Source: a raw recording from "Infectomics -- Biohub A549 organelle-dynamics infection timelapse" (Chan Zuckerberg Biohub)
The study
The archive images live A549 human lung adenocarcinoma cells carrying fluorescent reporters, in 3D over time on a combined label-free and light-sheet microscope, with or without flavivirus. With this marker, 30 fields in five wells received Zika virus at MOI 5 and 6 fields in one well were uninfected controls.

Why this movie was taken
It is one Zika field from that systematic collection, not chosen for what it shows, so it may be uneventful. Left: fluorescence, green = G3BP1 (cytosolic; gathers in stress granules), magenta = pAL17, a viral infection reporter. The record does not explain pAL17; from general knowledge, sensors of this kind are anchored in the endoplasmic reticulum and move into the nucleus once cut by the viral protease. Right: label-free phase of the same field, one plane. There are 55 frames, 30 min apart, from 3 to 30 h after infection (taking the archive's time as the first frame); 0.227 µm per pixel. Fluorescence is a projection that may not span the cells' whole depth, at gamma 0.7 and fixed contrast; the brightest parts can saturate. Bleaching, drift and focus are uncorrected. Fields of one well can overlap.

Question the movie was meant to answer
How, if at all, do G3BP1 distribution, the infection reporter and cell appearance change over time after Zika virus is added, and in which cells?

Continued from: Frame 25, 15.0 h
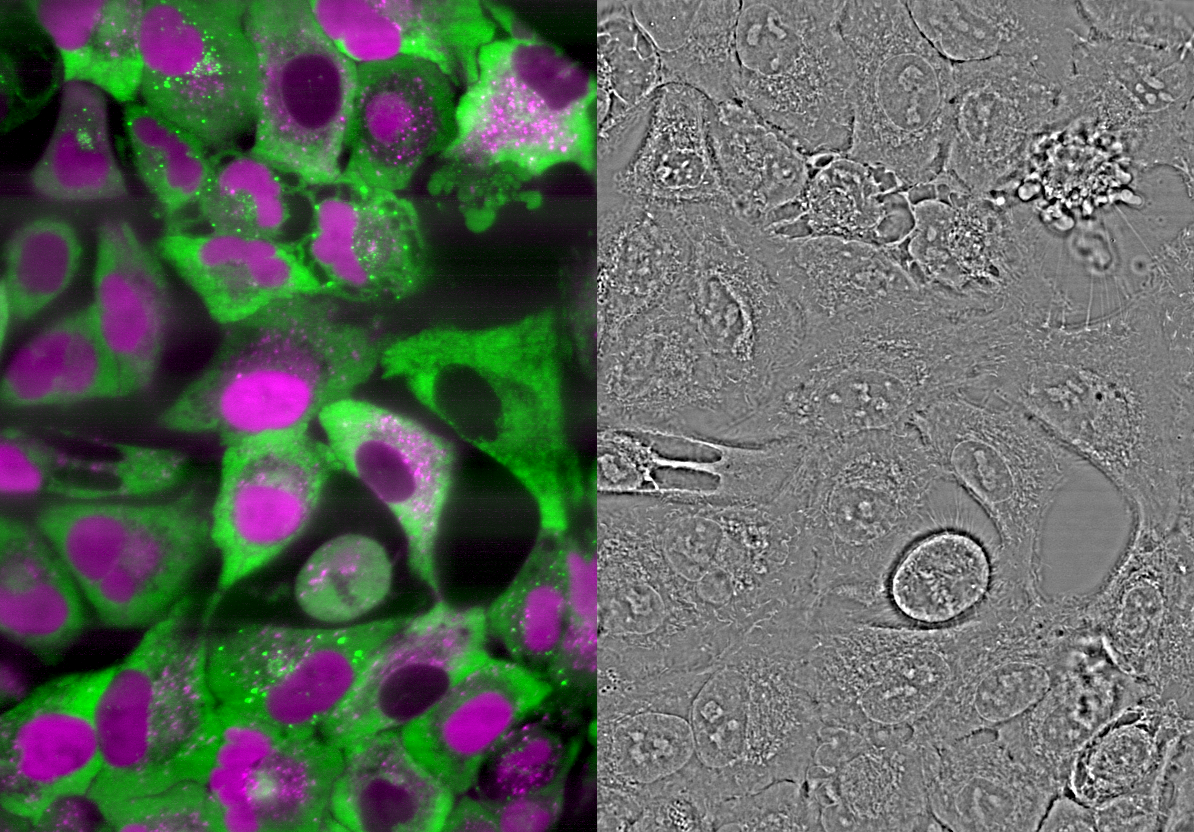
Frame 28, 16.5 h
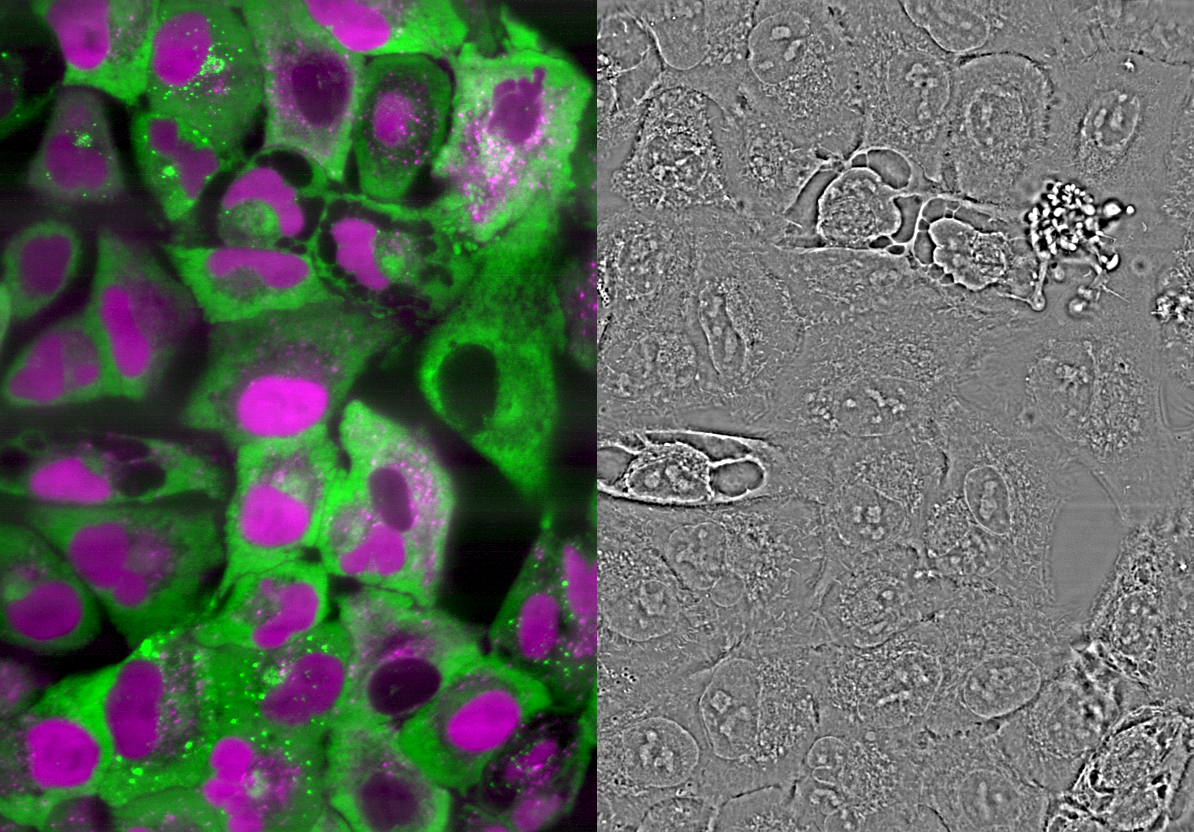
The lowest clustered cell completes division despite infection pressure. By 15.5 h it is two daughters with dim, ragged nuclei; by 16.0 h pAL17 has refilled them. Such fast recovery fits re-import of an existing soluble pool, so it is not new evidence of cleavage. Each nucleus re-forms indented around a juxtanuclear zone, as in the other lobed-nucleus cells. Perhaps an organelle or replication mass obstructs nuclear reassembly; lobed nuclei are also common in uninfected fields of this experiment, so the shape alone does not mark infection.

The two retracting cells are vacuolating: I had suggested failing adhesion, but their gaps now look like rounded vacuoles that exclude both reporters and are rimmed by thin cytoplasm. A spindle-shaped cell at the left side shows the same swelling. Zika induces vacuoles regarded as a sign of paraptosis in neural progenitors [PMC9555206]; their origin here is unproven. As most granules clear, G3BP1 regathers beside these nuclei, so granules and patches can interconvert.

Granules spread through the lower cells by 16.0 h. The apoptotic cell fragments, and the surviving pAL17-poor neighbour, still diffuse in G3BP1, spreads into its space.

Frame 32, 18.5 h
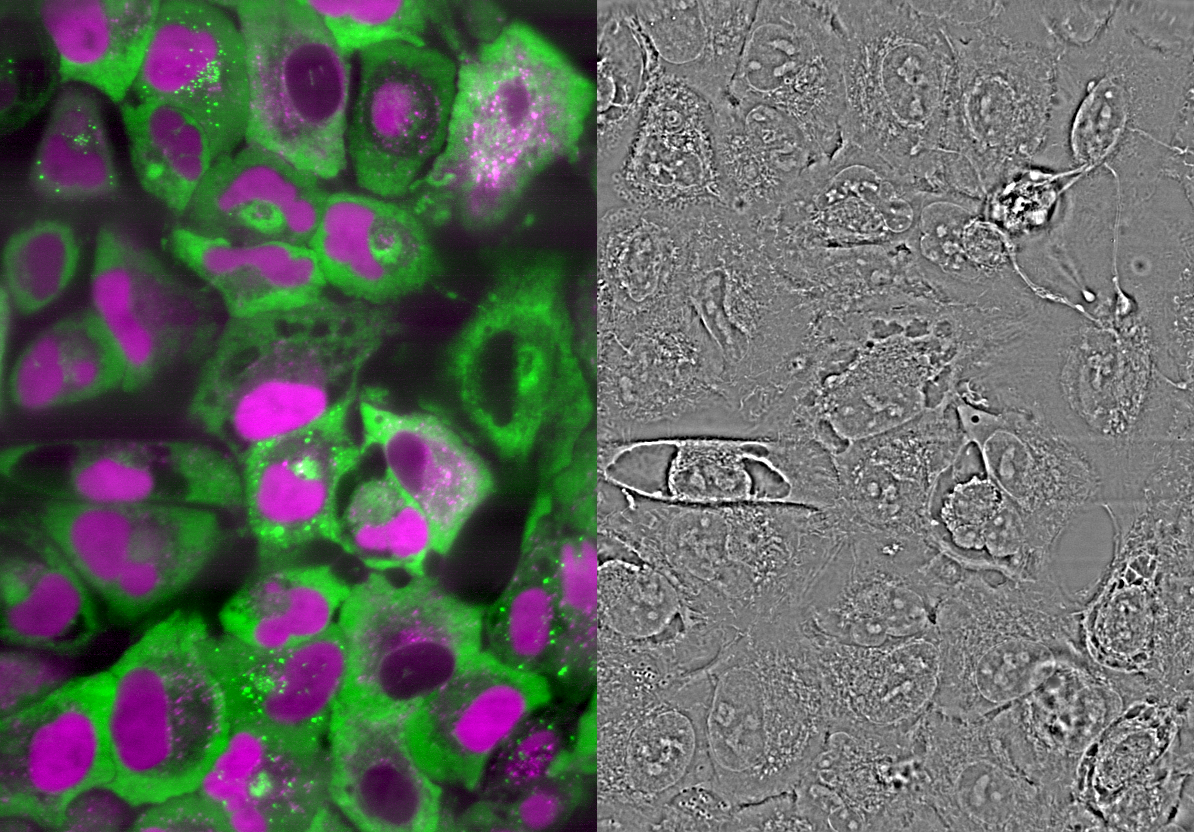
Vacuolation turns out to be reversible. In the two vacuolated lobed-nucleus cells the spaces shrink from 17.5 h and are nearly gone by 18.5 h, leaving smooth cytoplasm and a compact G3BP1 patch, now ring-like, in the nuclear notch. This weakens my reading of worsening stress and argues against committed paraptosis; the vacuoles may have emptied or been resorbed. The spindle-shaped cell stays swollen, while a lobed-nucleus clustered cell opens large spaces by 18.5 h. The left-hand neighbour, still granule-free, develops small vacuoles: its first clear change beyond a bright nucleus.

The surviving pAL17-poor cell gathers G3BP1 beside its nucleus from 17.5 h, and the nucleus indents while staying dark. Infection without reporting is again likely. No granules appear first, though a brief burst could fall between frames. The clustered cell below the left-hand neighbour reverses the order outright: a patch gathers beside its nucleus by 17.0 h while the cytoplasm is still smooth, and granules fill the cytoplasm only at 17.5 h. Granules therefore need not come first. They clear from one lower cell by 18.0 h, leaving it diffuse, but persist beside it.

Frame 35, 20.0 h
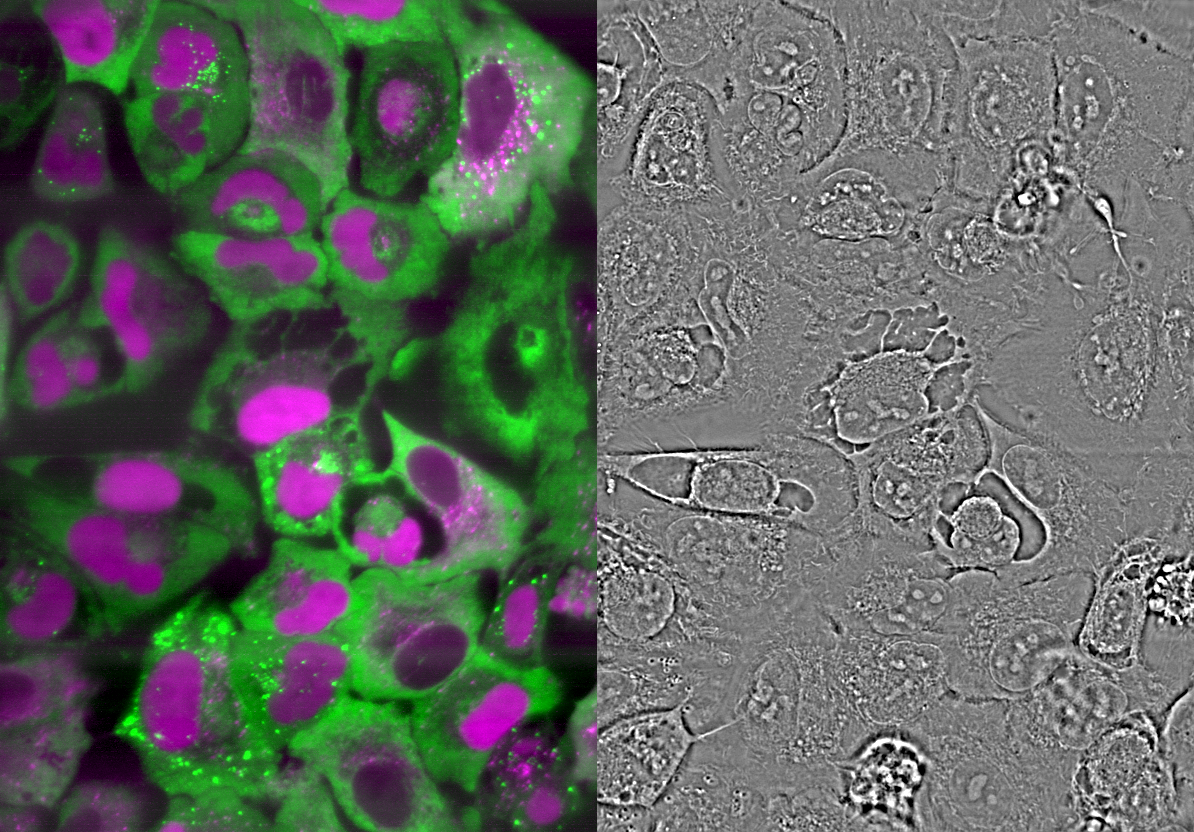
Infected-looking cells now diverge sharply, some dying while others mount a granule response. A bottom-edge cell with a bright lobed nucleus and a G3BP1 patch, intact at 18.5 h, is a blebbing ball by 19.0 h, leaving bare space that a neighbour enters by 19.5 h. Death, probably apoptosis, therefore also strikes pAL17-bright cells after a patch forms. A cell at the right edge is a similar ball by 20.0 h.

The large lower cell that had cleared its granules by 18.0 h is still diffuse in G3BP1 at 19.0 h, then full of large, mostly peripheral granules by 19.5 h. This is its second wave, after about 1.5 h without them, so condensation takes under 30 minutes and can recur. Probably translation stalls, partly recovers as eIF2α is dephosphorylated, and stalls again. The upper-right cell also forms granules; its nucleus shows more pAL17, but it is flattening, so cleavage is unproven.

The surviving pAL17-poor cell's patch becomes ring-like while its nucleus stays dark, strengthening the case for unreported infection. In other work mature Zika replication compartments are often doughnut-shaped [PMC8699624]. Vacuoles enlarge in the left-hand neighbour, still granule-free, and almost enclose the lobed clustered cell's nucleus and adjoining G3BP1-containing mass.

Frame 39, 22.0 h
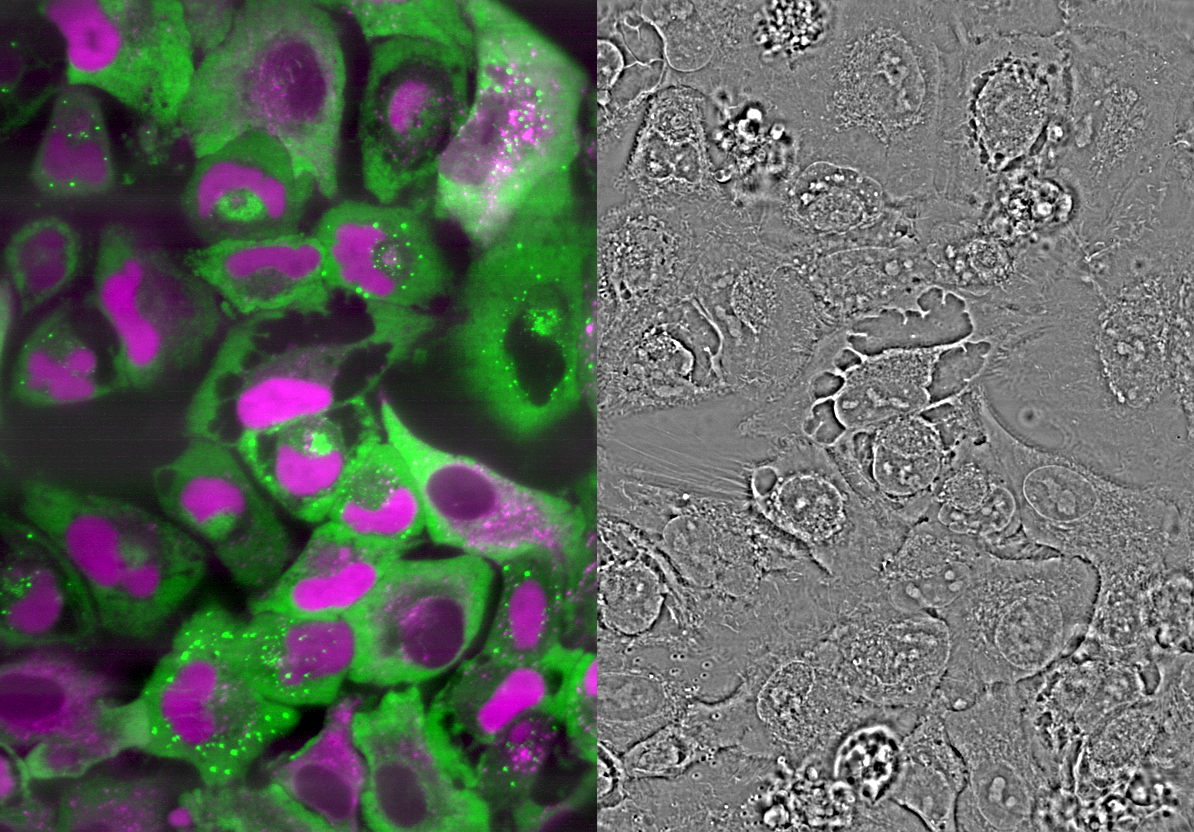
Large vacuoles collapse quickly in the lobed clustered cell. They still enclose its nucleus at 21.0 h, but by 21.5 h cytoplasm containing diffuse G3BP1 and granules fills the gap and the nucleus curves around a paler zone. Resorption or emptying to the outside could do this; either way, severe vacuolation is survivable for now. The spindle-shaped cell also shortens and loses most of its spaces, with G3BP1 gathering in its nuclear notch, so it too is no longer persistently swollen. The left-hand neighbour goes the other way, as its small vacuoles appear to merge, still without granules.

Death continues among infected-looking cells. The granular upper-edge cell becomes a blebbing ball by 21.0 h; its lobed-nucleus neighbour shrinks, then fragments by 22.0 h, so death is probably apoptotic in both. An adjacent cell spreads into the space.

The surviving pAL17-poor cell grows fine granules throughout its cytoplasm at 20.5 h while its G3BP1 ring is still bright; the ring then dims and breaks into granules at 21.0 to 21.5 h. Its nucleus stays dark. A patch can thus precede granules and dissolve into them, supporting interconversion. Below the cluster, coarse peripheral granules become smaller and more scattered as a nucleus indents.

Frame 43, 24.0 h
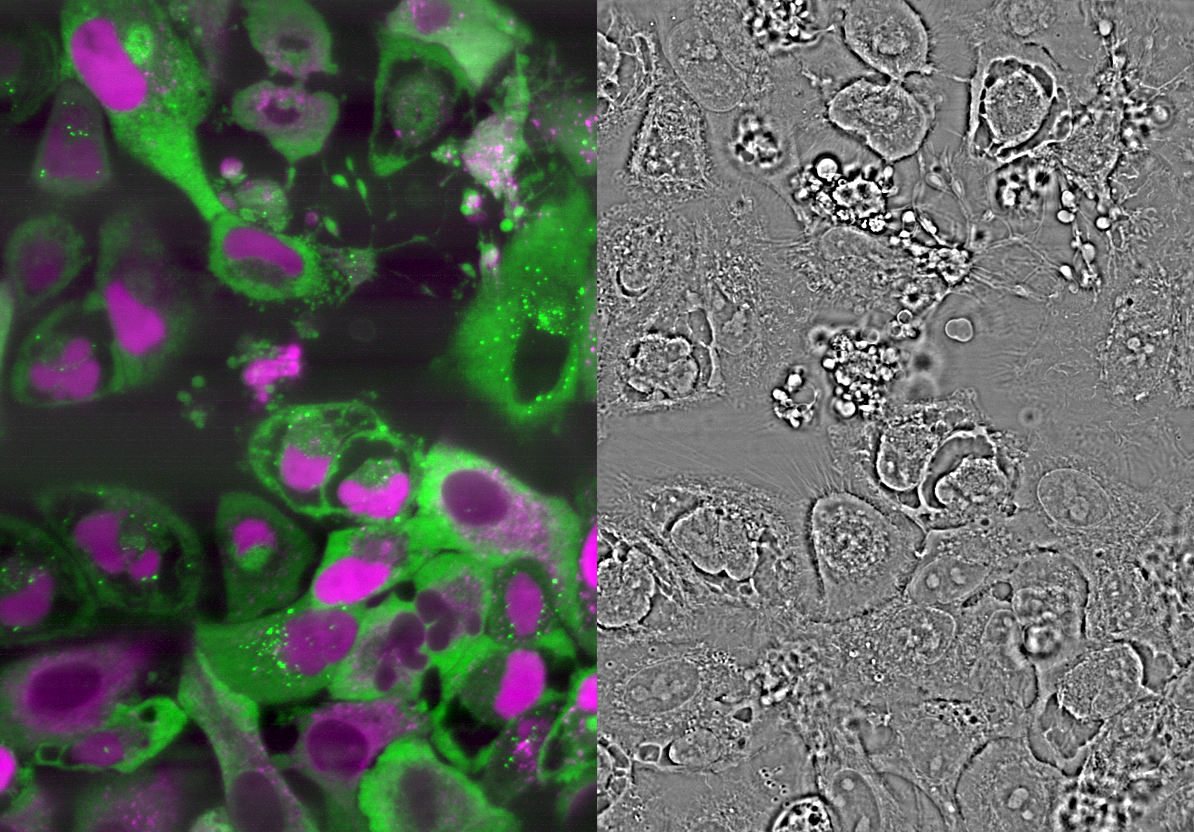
Death now accelerates among cells with very different G3BP1 histories, so no single G3BP1 pattern predicts it. The left-hand neighbour, still granule-free, keeps its huge vacuoles and bright nucleus until 23.5 h, then is pAL17-bright fragments by 24.0 h; severe vacuolation can therefore precede death as well as resolve. Of two lobed-nucleus cells above it, the granular one has rounded into blebs and lost its nuclear pAL17 by 23.0 h, and the patch-bearing one fragments by 23.5 h. The coarse-granule lower cell has retracted by 22.5 h, and the upper-right cell collapses by 24.0 h. Beaded retraction fibres cross the emptied ground.

pAL17 dims in the patch-bearing cell's nucleus shortly before fragmentation. Another upper cell loses nuclear pAL17 as vacuoles encircle its visible nucleus, perhaps from envelope leakage or reporter loss, so a dark nucleus need not mean uninfected.

Cells with dim nuclei still divide: one below the cluster rounds and splits by 23.0 h, its daughters' nuclei becoming dark and multilobed, much like those in uninfected fields of this experiment, and an upper cell divides by 24.0 h. In the clustered cells the vacuoles reopen and the bright G3BP1 patch disperses.

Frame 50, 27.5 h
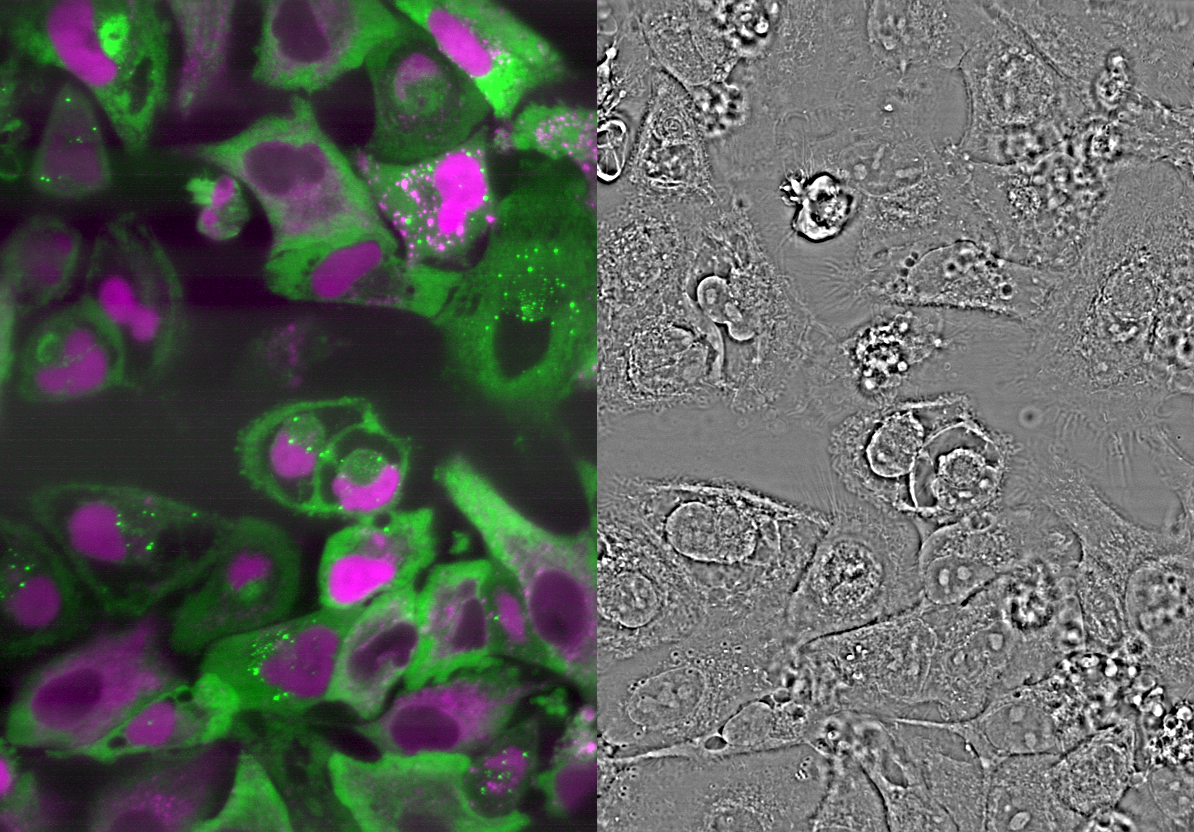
Death now moves to its late stage while survivors reoccupy the space. The left-hand neighbour's apoptotic remains swell into pale, smooth blebs by 26.0 to 26.5 h, then lose nearly all of both reporters by 27.0 h. This is probably secondary necrosis: uncleared fragments rupture and soluble proteins leak out. A vacuolated, pAL17-bright lower cell is still alive at 27.0 h, when G3BP1-containing cytoplasm has refilled much of its vacuole space, but by 27.5 h it has broken into blebs, so shrinkage of vacuoles does not guarantee recovery.

A daughter of the last upper division migrates into the bare area, its nucleus still dark but bilobed by 27.0 h. Beside it arrives a very pAL17-bright cell full of reporter-bearing particles. Some may be engulfed debris, though many were present on arrival.

Vacuolation again proves variable. The clustered pair stays vacuolated but alive, while the upper encircled cell loses its vacuoles by 26.0 h and shows weak, crescent-shaped nuclear pAL17, so its reporter loss was incomplete or reversible. The upper-left cell's notch patch intensifies. The large pAL17-poor cell keeps its granules and dark nucleus as it spreads.

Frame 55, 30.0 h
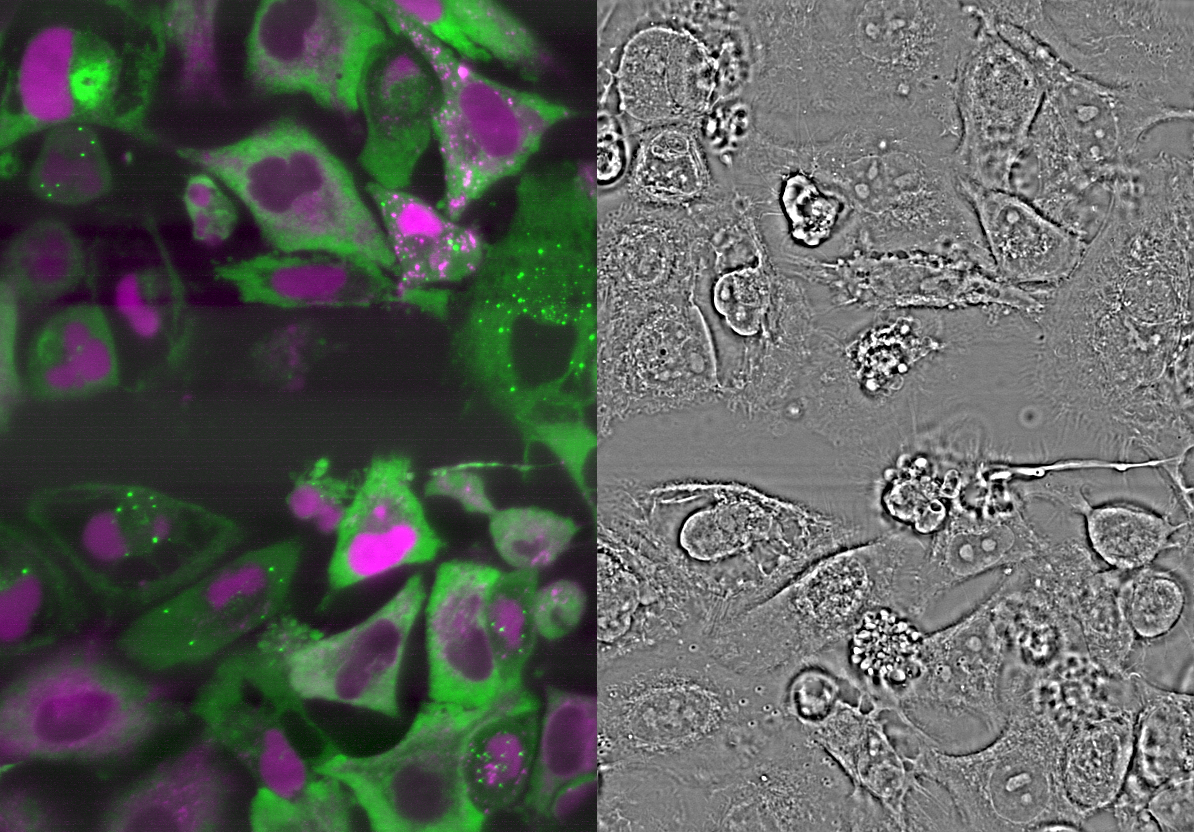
By the end, cells with different G3BP1 states are still dying while others survive or divide. Vacuolation finally precedes death in the clustered pair: one cell fragments by 28.0 h, and its neighbour keeps its encircling vacuole, granules and pAL17-positive nucleus through 29.5 h, then fragments by 30.0 h. A vacuolated, pAL17-positive cell at the lower left also collapses into blebs by 28.0 h. The lower granular cell, without comparable vacuoles, becomes a ball of blebs by 29.5 h, in under 30 minutes, so giant vacuoles are not required for this probably apoptotic collapse.

Sisters can part ways. The cell that fragmented by 28.0 h and the brightest pAL17 cell, alive and still diffuse in G3BP1, are the two daughters of the lowest clustered cell. The third original clustered cell, dark-nucleated and diffuse in G3BP1 until now, loses its nuclear outline by 29.5 h and is two rounded daughters by 30.0 h.

Survivors vary too. The upper-left cell's notch patch remains compact and intense. The large pAL17-poor cell disperses its granules around a still-dark nucleus. Infection, stress response and death thus appear loosely coupled. Uninfected fields of this experiment, sampled to 30 h, show no comparable granules, giant vacuoles or spreading death, so Zika probably drives these changes, though which cells it entered stays unproven.

